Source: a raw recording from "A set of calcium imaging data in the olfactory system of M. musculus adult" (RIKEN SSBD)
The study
In vivo two-photon GCaMP imaging of the adult mouse olfactory system (sensory neuron cell bodies, their axon terminals in glomeruli, and mitral/tufted cells), comparing activity during nasal airflow and during odors at several dilutions. No stimulus or breathing traces accompany the files.

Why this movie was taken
It is one recording of a series pairing valeraldehyde or benzaldehyde with continuous or periodic airflow; it was not chosen for what it shows. Inferred from file labels: valeraldehyde 1:100, with continuous nasal airflow in place of sniff pulses (the odor itself may be pulsed). The signal is from mitral/tufted cells, inferred to be dendrites in glomeruli; the GCaMP variant is not recorded. Both panels show the same 509 x 24 µm strip, 0.66 µm per pixel. Top: fluorescence, fixed contrast, lightly smoothed. Bottom: dF/F against the 47-52 s mean, 4 µm blur: black no change, red +30%, yellow +80%, white +150% or more, blue -25%, cyan -50%. 207 frames, 0.106 s apart, each the mean of 3 scans, cover 47.0-68.8 s of a 76 s recording. Odor onset is not recorded; about 54 s is inferred from other sampled trials of the series. No motion or bleaching correction; detector offset not subtracted.

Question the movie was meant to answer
Does mitral/tufted calcium signal change around odor delivery under continuous airflow and, if so, where along the strip, in which direction and with what time course?

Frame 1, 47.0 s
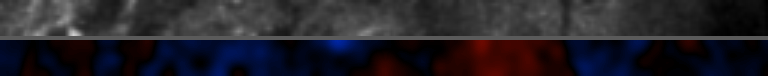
Mitral and tufted cells are the olfactory bulb's output neurons. Each typically sends one apical dendrite into a single glomerulus, where it branches into a tuft and receives glutamate from sensory axons that share one odorant receptor. Periglomerular and short-axon cells can inhibit those axons and tufts, so an odor may raise calcium in some glomeruli and lower it in others. GCaMP reports that calcium, which enters through voltage-gated channels and glutamate receptors. Sniffing normally delivers odor in pulses, and airflow itself can drive sensory neurons mechanically; here steady airflow replaces the pulses, so the test is how the output cells respond to valeraldehyde without that rhythm.

The odor is probably still some seconds away, and the network is idling rather than silent. Fine-textured neuropil, presumably dendritic tufts, fills much of the strip, with a few brighter processes near one end. One stretch about 90 µm wide, the size of a mouse glomerulus, sits only about 7% above its own pre-odor mean, 14% at its brightest, and stops at a narrow dark gap, perhaps a vessel or glomerular border. Its neighbours lie slightly below theirs. That sharp edge suggests spontaneous activity shared by the tufts of one glomerulus, although a single frame cannot exclude noise or slight tissue movement.

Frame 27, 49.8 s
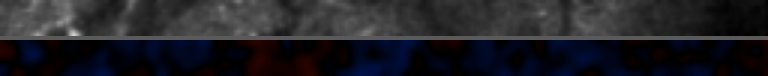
The output cells hold a steady resting state with no sustained change in any part of the strip, as expected if the odor has not yet arrived. The tufts and brighter processes keep their form and resting fluorescence, while rises and dips of about 5-10% appear in different places. The stretch that stood out at 47.0 s was back near its mean by 47.4 s. A patch across the dark gap rose briefly at 48.0-48.3 s, and a mid-strip stretch about 70 µm wide swung from 5% below baseline at 48.8 s to 5% above it at 49.3 s, then dipped again by 49.8 s.

These swings are brief, but they are not random over space: the two halves of the 90 µm stretch rise and fall together, while tissue just across the gap varies almost independently. That pattern, with no measurable sideways shift, fits weak spontaneous activity shared by the tufts of one glomerulus better than noise, although small movements in depth remain possible. An odor response should exceed this flicker or outlast it.

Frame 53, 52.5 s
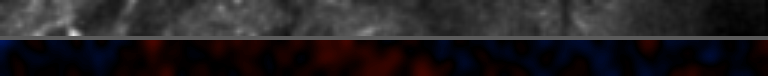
The output cells remain at rest, with one broad but brief calcium-like rise and no lasting shift, consistent with valeraldehyde not yet having arrived. At 50.2 s, neuropil on both sides of the dark gap brightened together over roughly 160 µm, by about 7-8% on average and 13% at most. By 50.7 s the rise was gone, and the tissue before the gap lay slightly below its mean. Later swings, beyond the gap at 52.1 s and mid-strip at 52.5 s, are no larger than the earlier flicker.

This rise crossed the gap, so neighbouring glomeruli can occasionally fire a short burst together, perhaps through airflow-driven sensory input or shared local circuits. It is the exception: overall, the tissue on the two sides still rises and falls largely independently, as separate glomeruli would. A fast GCaMP could decay that quickly, but a slight shift in depth would look much the same. A one-off rise this size is therefore not enough to identify an odor response; persistence will matter more.

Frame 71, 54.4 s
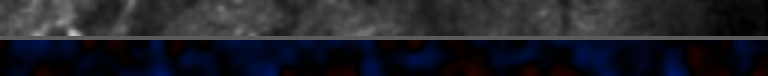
The tufts just beyond the dark gap produce a brief calcium-like rise at 53.8 s, but no output-cell response has become sustained by 54.4 s. The rise is about 8% above the mean, 14% at its brightest, covers roughly 65 µm, stops sharply at the gap and is absent at 53.5 and 54.1 s. That extent fits tufts of one glomerulus sharing a short burst of sensory input, and it supports the gap as a glomerular border that only some events cross. Slight movement in depth could still mimic this if the two sides differ in structure.

A weaker mid-strip rise, widest at 52.8 s, fades over the next second. Much of the strip then lies 1-5% below its mean at 54.1-54.4 s. Early inhibition by local interneurons is possible near the inferred odor onset, but the dip is shallow and patchy, and within the earlier flicker. It would need to deepen or persist to count as suppression.

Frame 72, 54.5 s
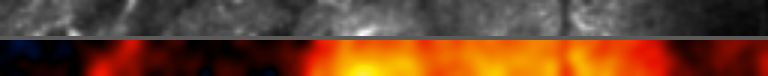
The mitral and tufted cells now respond strongly, very probably to valeraldehyde reaching the epithelium, given the inferred onset near 54 s. Within about 0.1 s, dendritic calcium rises about 45-65% above the pre-odor mean through most of a roughly 240 µm span, from mid-strip to beyond the dark gap, and nearly doubles at one bright mid-strip process, far exceeding the earlier flicker. That span could hold two to four glomeruli. The rise is strongest in mid-strip tufts and weaker at the gap, as expected if little GCaMP-filled dendrite lies there.

Sensory axons probably release glutamate nearly together, depolarizing the tufts and opening calcium channels, perhaps amplified by external tufted cells. A smaller rise of about 20% follows a bright process near the other end, while most tissue between changes by less than 5%. This selectivity, with structures staying in place, argues against movement, though persistence is untested. The shallow dip at 54.1-54.4 s was not the start of lasting suppression in the responding stretch.

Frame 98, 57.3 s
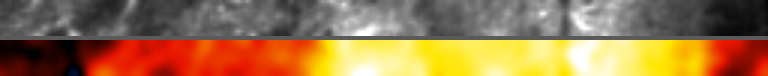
The glomerular tufts, very probably driven by valeraldehyde, now fire in regular waves about 0.6 s apart. Core calcium peaks at 54.8, 55.4, 56.0, 56.5 and 57.2 s, mostly 110-150% above rest, and falls to about 55-90% between, the tufts just beyond the gap swinging most. No such rhythm was present before onset. Pulsed odor entering the steady airflow would explain it, with sensory axons releasing glutamate at each pulse; rhythmic airflow that starts with the odor is the main alternative. In other work, mitral and tufted cells follow odor pulses well above this rate [PMC9145232].

The tissue I called little changed at 54.5 s was late rather than unresponsive: a roughly 80 µm stretch, about one glomerulus, passes 100% at 54.7-54.8 s, about 0.1 s behind the core, its tuft texture brightening in place. It follows every later wave with a similar lag but much more weakly, about 50% at 55.5 s and 35% by 57.3 s, while the mid-strip core keeps most of its first peak. The lag may reflect less sensitive receptors; the steep decline, receptor adaptation or local inhibition of axons and tufts. The first 55 µm or so changes by less than 10%, so the response is widespread but not uniform, with no clear suppression.

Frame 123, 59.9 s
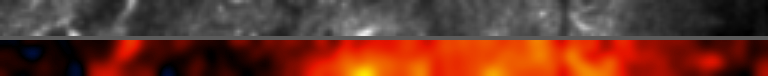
The glomerular tufts keep firing in step, with a wave every 0.6 s, so their drive is rhythmic. Core calcium peaks at 57.8, 58.3, 59.0 and 59.6 s, at about 95-120% mid-strip and nearer 135-145% just beyond the gap, and falls to about 40-55% at 57.5, 58.1, 58.7, 59.3 and 59.9 s. Such a constant interval favours pulsed valeraldehyde, or airflow changes locked to it, over a wandering bulb rhythm. The peaks have shrunk by only about a fifth mid-strip since the response began, so this core adapts little.

The late-responding stretch answers every wave about 0.1 s behind the core, but reaches only 23-32% and falls to about 6-14% between. Receptor adaptation, weaker sensory input or feedback inhibition could keep these responses small. A bright process beside it stays raised between waves, declining slowly from about 35% to 25%, so it probably belongs to differently driven cells. Its unresponsive neighbour stays at baseline.

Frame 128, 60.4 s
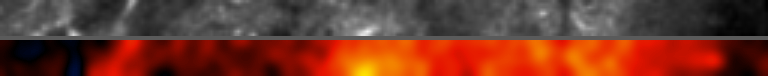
The glomerular tufts fire another joint burst, the tenth since onset and on the same 0.6 s schedule, and its speed shows how sharply their shared drive arrives. Core calcium, already raised about 40%, jumps to roughly 90% within 0.1 s, peaks near 95-125% at 60.1-60.2 s and falls back to about 35-50% by 60.4 s. Near-synchronous glutamate release could produce that rise; input ending, inhibition and calcium clearance could shape the fall.

The late stretch again lags the core by about 0.1 s, reaching only about 25% at 60.2-60.3 s. The constant lag suggests weaker input reaching threshold later, or spread through local circuits.

The upper part of the bright process dims as the core peaks and brightens as it falls, as it did in many of the earlier waves. Inhibition of those cells by each burst could cause this, as could slight tissue movement with each pulse, but the process is too small and distant to explain a core rise with its structures in place.

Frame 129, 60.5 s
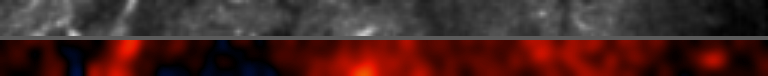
The output cells are coming off the joint burst, probably because sensory glutamate input has dropped and calcium is being cleared, with local inhibition perhaps hastening the fall. Within about 0.1 s, core tufts drop from about 37-47% to 12-19% above rest, with the brightest mid-strip spot still near 33%. Tissue further beyond the gap drops from about 25% to near baseline, except for one small spot still about 20% raised, and the late stretch falls to baseline.

The fall is no faster than in the earlier waves, so it needs no movement to explain it, and tuft texture stays in place. What is new is its depth: the core has now passed the roughly 40% level at which the most recent troughs turned upward. The bright process near the other end stays about 25% raised. On the 0.6 s schedule another burst is due about now, so the next moments should show whether the drive continues.

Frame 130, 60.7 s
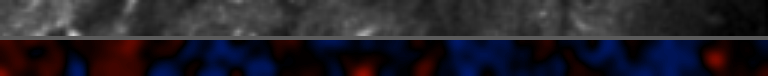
The mitral and tufted cells have now lost almost all their evoked signal, for the first time since the strong response began, probably because sensory drive has ended. The burst due at about 60.6 s on the 0.6 s schedule has not come; instead core tufts fall within about 0.1 s from 12-19% to within a few percent of rest. Only the brightest mid-strip spot and a small spot far beyond the gap stay about 10% raised. The bright process near the other end drops from about 25% to 10%, its steepest fall since onset.

That even this steadily raised process gives way suggests the whole response is ending rather than passing through another trough. Calcium clearance alone could bring the signal down to rest; it should then level off there, so any further fall would point to inhibition or lost resting input. No sideways shift accompanies the drop, but a small shift in depth remains possible.

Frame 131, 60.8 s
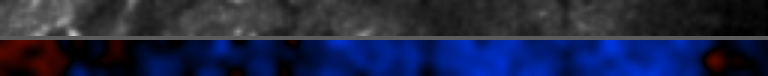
The output cells have dropped below their resting level, probably because drive has lapsed and inhibition has cut the activity that normally sustains resting calcium. Core tufts mid-strip and beyond the gap go from about rest to roughly 12-18% below within 0.1 s, over some 250 µm, and the brightest mid-strip spot now joins them about 10% below. The late stretch dips by only about 5%, and the bright process returns to baseline.

Because the dip is deepest where the bursts were strongest, feedback from periglomerular, short-axon or granule cells, or the output cells' own after-hyperpolarization, could explain it. The tissue at the other end stays about 6% raised, arguing against a uniform loss of light. The fall continues smoothly from the end of the last burst and is slower than that burst's own decline, as expected of calcium still being cleared. A tilt or shift in depth is therefore not needed, though not excluded. Suppression would have to outlast this moment.

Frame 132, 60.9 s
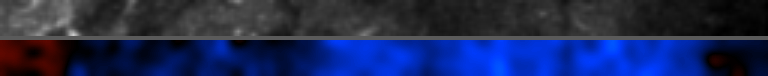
The mitral and tufted cells sink further below rest, and the dip spreads, consistent with inhibition cutting the spontaneous firing that sustains resting calcium. Core tufts mid-strip and beyond the gap deepen from about 12-18% to 20-25% below their pre-odor mean. The core's mid-strip edge, only about 11% down a moment ago, joins them at about 20%, its short bright process dimming without shifting sideways. The late stretch stays only about 7-10% below, and the small raised spot far beyond the gap fades to baseline.

The dip has now deepened through successive frames, so it is not single-frame flicker, but it has lasted too briefly to establish suppression. The core's step down is smaller than the last one, perhaps because calcium is nearing a floor. The far end still sits about 7% up, ending abruptly beside the dipping tissue; a separately driven glomerulus could explain that, as could a tilt in depth.

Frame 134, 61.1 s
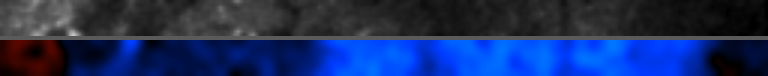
The core output cells are still losing calcium, as expected if inhibition continues to hold down their resting activity, and the dip is no longer just a momentary undershoot. Core tufts go from 20-30% to about 25-35% below their pre-odor mean over roughly 250 µm. The dip also reaches further beyond the gap, where the small raised spot has almost gone. It stays shallower at the gap itself, which probably holds little dendrite. The drop has lasted about 0.4 s, longer than the pre-odor flicker, and is slowing, as if calcium were approaching a floor.

The slanting bright process near the other end, close to baseline at 60.8 s, now dims along its length to about 20-25% below, while tissue on either side falls much less. Inhibition of those cells after their own response is possible, but a thin structure slipping slightly out of focus would look the same. The still-raised far end also leaves a depth tilt open, so suppression is favoured but unproven.

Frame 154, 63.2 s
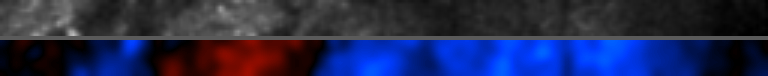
The core output cells stay below rest for more than 2 s, well beyond the earlier flicker, which supports lasting suppression after the odor response. Core tufts lie about 35% below their pre-odor mean from 61.3 to 62.1 s, and their small spontaneous swings almost disappear there while those of the late stretch continue, as expected if firing rather than focus has changed. Prolonged inhibition, after-hyperpolarization or adapted sensory input could do this. A matching low follows the response in a second trial with the same odor and airflow, so chance drift is an unlikely cause.

The mid-strip core nearest the late stretch begins to recover first, from about 62.4 s, reaching 20% below rest by 63.2 s against roughly 22-26% further along. No joint burst appears.

The late stretch recovers separately: small raised spots at 61.4-61.8 s merge, and by 62.9-63.2 s its core-facing half is about 14% above rest. This climb takes over a second, unlike the 0.1 s evoked bursts, so it suggests gradual release from inhibition or weak unsynchronized input. It ends sharply at the still-suppressed core, as separately controlled glomeruli would. The far end meanwhile settles to near baseline while the core stays low.

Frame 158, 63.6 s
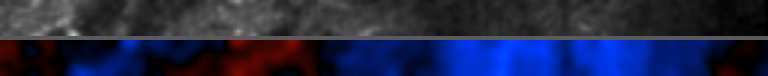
The core output cells now separate clearly into two groups, probably because inhibition or after-hyperpolarization wears off sooner in some glomeruli than in others. The core tufts nearest the late stretch, already ahead at 63.2 s, rise from about 19% to 8% below rest by 63.6 s, and the short bright process among them brightens again in place. This stretch is about 75 µm wide, close to one glomerulus. The core beyond it, on both sides of the gap, stays about 21-25% below, so the core I treated as one unit probably contains glomeruli that recover independently.

The late stretch meanwhile eases to about 8-10% above rest, its outer part returning to baseline, so its slow climb has stalled. These opposite changes argue against a uniform shift in brightness. The core step continues a climb of more than a second and exceeds this tissue's pre-odor flicker, so it is probably real recovery, though refocusing of the bright process could add to it.

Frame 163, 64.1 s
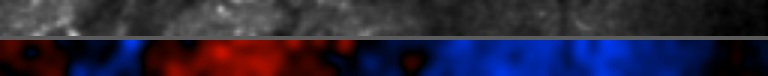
The late-responding tufts are active again on their own, probably because they have been released from inhibition or receive weak local sensory input while the core is still held down. In the half of this stretch nearer the core, calcium rises from about 8% to 20% above rest, with the clearest step at 63.7-63.8 s. The outer tufts, at baseline at 63.6 s, reach about 10% by 64.0 s, and the stretch then eases slightly. The climb I saw stall at 63.6 s has therefore resumed. The size resembles this stretch's later responses during the joint bursts, but no core burst accompanies it, so a shared odor pulse is unlikely. Rebound firing or an odor-offset response is possible.

The near core holds its partial recovery, at about 5-10% below rest and nearing rest at the end, and its short bright process approaches baseline. The core on both sides of the gap eases only to about 15-20% below, supporting glomerulus-specific recovery. The slanting process stays low beside the rising tufts, so small focus changes remain possible.

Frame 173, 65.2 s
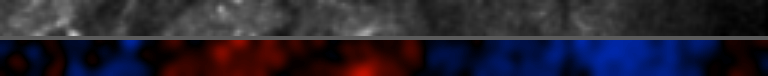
The core's mid-strip output cells may be escaping their post-odor low, probably as inhibition eases or a weak burst of input arrives. Until 65.0 s the near core only wavers, from about 5% above rest at 64.4 s to 6% below at 64.9 s, so its partial recovery had stalled. By 65.2 s its tufts are about 7% above rest and the short bright process about 15%, while the adjoining core eases from about 17% to 6% below. These two rise together. Tufts beyond the gap recover less, staying about 11-13% down, so their low state has lasted more than 4 s.

The late stretch does not share this step; it declines from about 15% to under 10%, as if its own excitation were fading. A joint odor pulse is therefore unlikely. The step somewhat exceeds the pre-odor flicker of the same tissue, but it is seen only at the end, and the bright process slipping into focus could contribute, so lasting recovery is still unproven.

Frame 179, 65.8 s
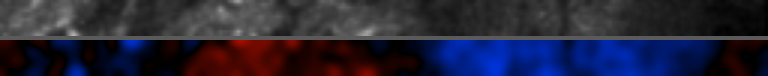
The mid-strip output cells have not made a joint lasting escape: the adjoining core slips back while the near core stays slightly above rest, so inhibition or after-hyperpolarization probably still holds one group of glomeruli down. The adjoining core eases to about 5% below rest at 65.2-65.4 s, then falls again to about 15% below by 65.8 s. The near core slips too, from about 9% to 3-4% above. The two therefore move together around different levels, as if a weak shared input reached both. Tufts beyond the gap remain about 12-16% below, extending their low state past 4.5 s.

The late stretch reaches about 17% above rest in its inner half at 65.3 s, just as the near core peaks, and both hold until about 65.6 s before fading. My 65.2 s note was therefore too quick to separate them on this occasion, though the change is small. The sharp boundary inside the core persists, supporting separately controlled glomeruli, although slow depth drift is not excluded.

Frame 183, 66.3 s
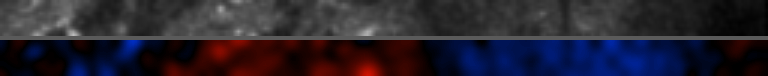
The output cells stay in two states on either side of a fixed border within the core, probably because inhibition or after-hyperpolarization is fading at different rates in different glomeruli. The near core stays about 4-7% above rest, so its return to rest, unproven at 65.2 s, has now held for about 1 s. Tufts in the adjoining core ease from about 15% to 7% below rest, and those beyond the gap stay about 11-14% below. Their low state now exceeds 5 s, but the latest easing is within flicker.

The inner late stretch brightens again to about 15% by 66.0-66.1 s, then falls to about 8% by 66.3 s, so the fading I noted at 65.8 s was only a fluctuation. Weak, unsynchronized input could cause this. The border coincides with a change from brighter to dimmer neuropil, as separate glomeruli might show, although differences in labelling or slow depth drift could contribute.

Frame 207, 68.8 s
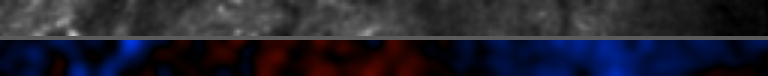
The output cells settle into an uneven recovery, with the tufts beyond the gap still about 11% below rest some 8 s after the last joint burst, up from about 35% at their lowest. Lasting inhibition or reduced sensory input could explain this, but slow depth drift or bleaching may contribute to so small a deficit. The adjoining core swings between roughly 13% below rest (66.7 and 68.4 s) and 3-4% below (67.1 and 68.8 s), so the easing I noted at 66.3 s was only a fluctuation.

The near core rises and falls in step with it, around a higher level: about 11% up at 67.1 s, near rest at 67.5 and 68.4 s. The late stretch does not follow these swings, so weak input common to the two core glomeruli is more likely than movement of the whole strip. The late stretch instead holds near 12% in its inner half at 67.5 s, ending at a dim seam in the neuropil, as a separate glomerulus would, then fades to a few percent.

Overall, the calcium signal rose in about ten regular bursts across several glomeruli, then fell below rest mainly in the core, with no second train of bursts by 68.8 s.

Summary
Mitral and tufted cells carry odor information out of the olfactory bulb. Their dendritic tufts receive glutamate from sensory axons in glomeruli, where local interneurons regulate both partners. From 47.0 to 54.4 s the tufts idled, with brief calcium changes of up to about 15%, often shared within one glomerulus-sized stretch. At 54.5 s, tufts along roughly 240 µm rose about 45-65% within 0.1 s, very probably because valeraldehyde had arrived. A neighbouring stretch followed about 0.1 s later, peaked above 100%, then responded much more weakly. The tufts fired ten waves 0.6 s apart, ending with the peak at 60.1-60.2 s; the core peaked at about 95-150% and fell to 40-90% between. The next wave did not come. Core calcium fell through rest by 60.7 s and stayed about 35% below it at 61.3-62.1 s. Recovery was uneven: the late stretch was modestly above rest from about 62.5 s and the near core hovered around rest from about 64.3 s, but tufts beyond the gap were still about 11% down at 68.8 s. Inhibition, after-hyperpolarization or reduced input could explain the low phase.

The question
Yes, in this trial. Calcium rises from 54.5 s over most of the strip, most strongly from mid-strip to beyond the dark gap, and lasts about 6 s in regular waves; the first 55 µm or so changes little. The later decrease is confined mainly to the tissue that responded most, is clear at 60.8 and 63.6 s, and is fading by 68.8 s. Both phases recur in a second valeraldehyde trial with continuous airflow and, with different glomerular patterns, in two benzaldehyde trials. In two valeraldehyde trials with periodic airflow, the activity locked to the airflow also shrinks sharply in the core just after the response. Reduced neural activity is therefore more likely than depth drift or bleaching, though neither was corrected. Without stimulus times, a breathing trace or a blank, odor cannot be fully separated from airflow. The unsubtracted detector offset probably makes the percentages too small, most of all in dim tissue.

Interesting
1. A regular rhythm under continuous airflow. Ten waves at 0.6 s intervals appeared only during the response, with no such rhythm before or after. The interval equals that of the artificial sniffs in the periodic trials, where glomeruli follow the airflow even before odor. Here pulsed odor, or airflow pulses accompanying it, is the likely driver. I am confident of the rhythm and fairly confident that it is imposed from outside. Recording odor concentration and nasal pressure together would settle it.

2. A late, rapidly fading response. One glomerulus-sized stretch lagged the core by about 0.1 s in every wave and dropped from about 135% to 55% between its first and second peaks, while the mid-strip core hardly changed. Less sensitive or faster-adapting receptors, or stronger presynaptic inhibition, could explain this. I am confident of both features. Varying concentration should change a sensitivity-related lag; imaging the sensory axons, with and without GABA-B block, would show where the decline arises.

3. Uneven recovery. The low phase ended sooner on one side of a border within the core, suggesting glomerulus-specific inhibition or cell-intrinsic recovery. During the low the core's small spontaneous swings nearly vanished while those of the late stretch continued, which focus drift would not easily produce. I am confident of the pattern and unsure of its mechanism. Recording output-cell firing with local GABA blockade would test inhibition.

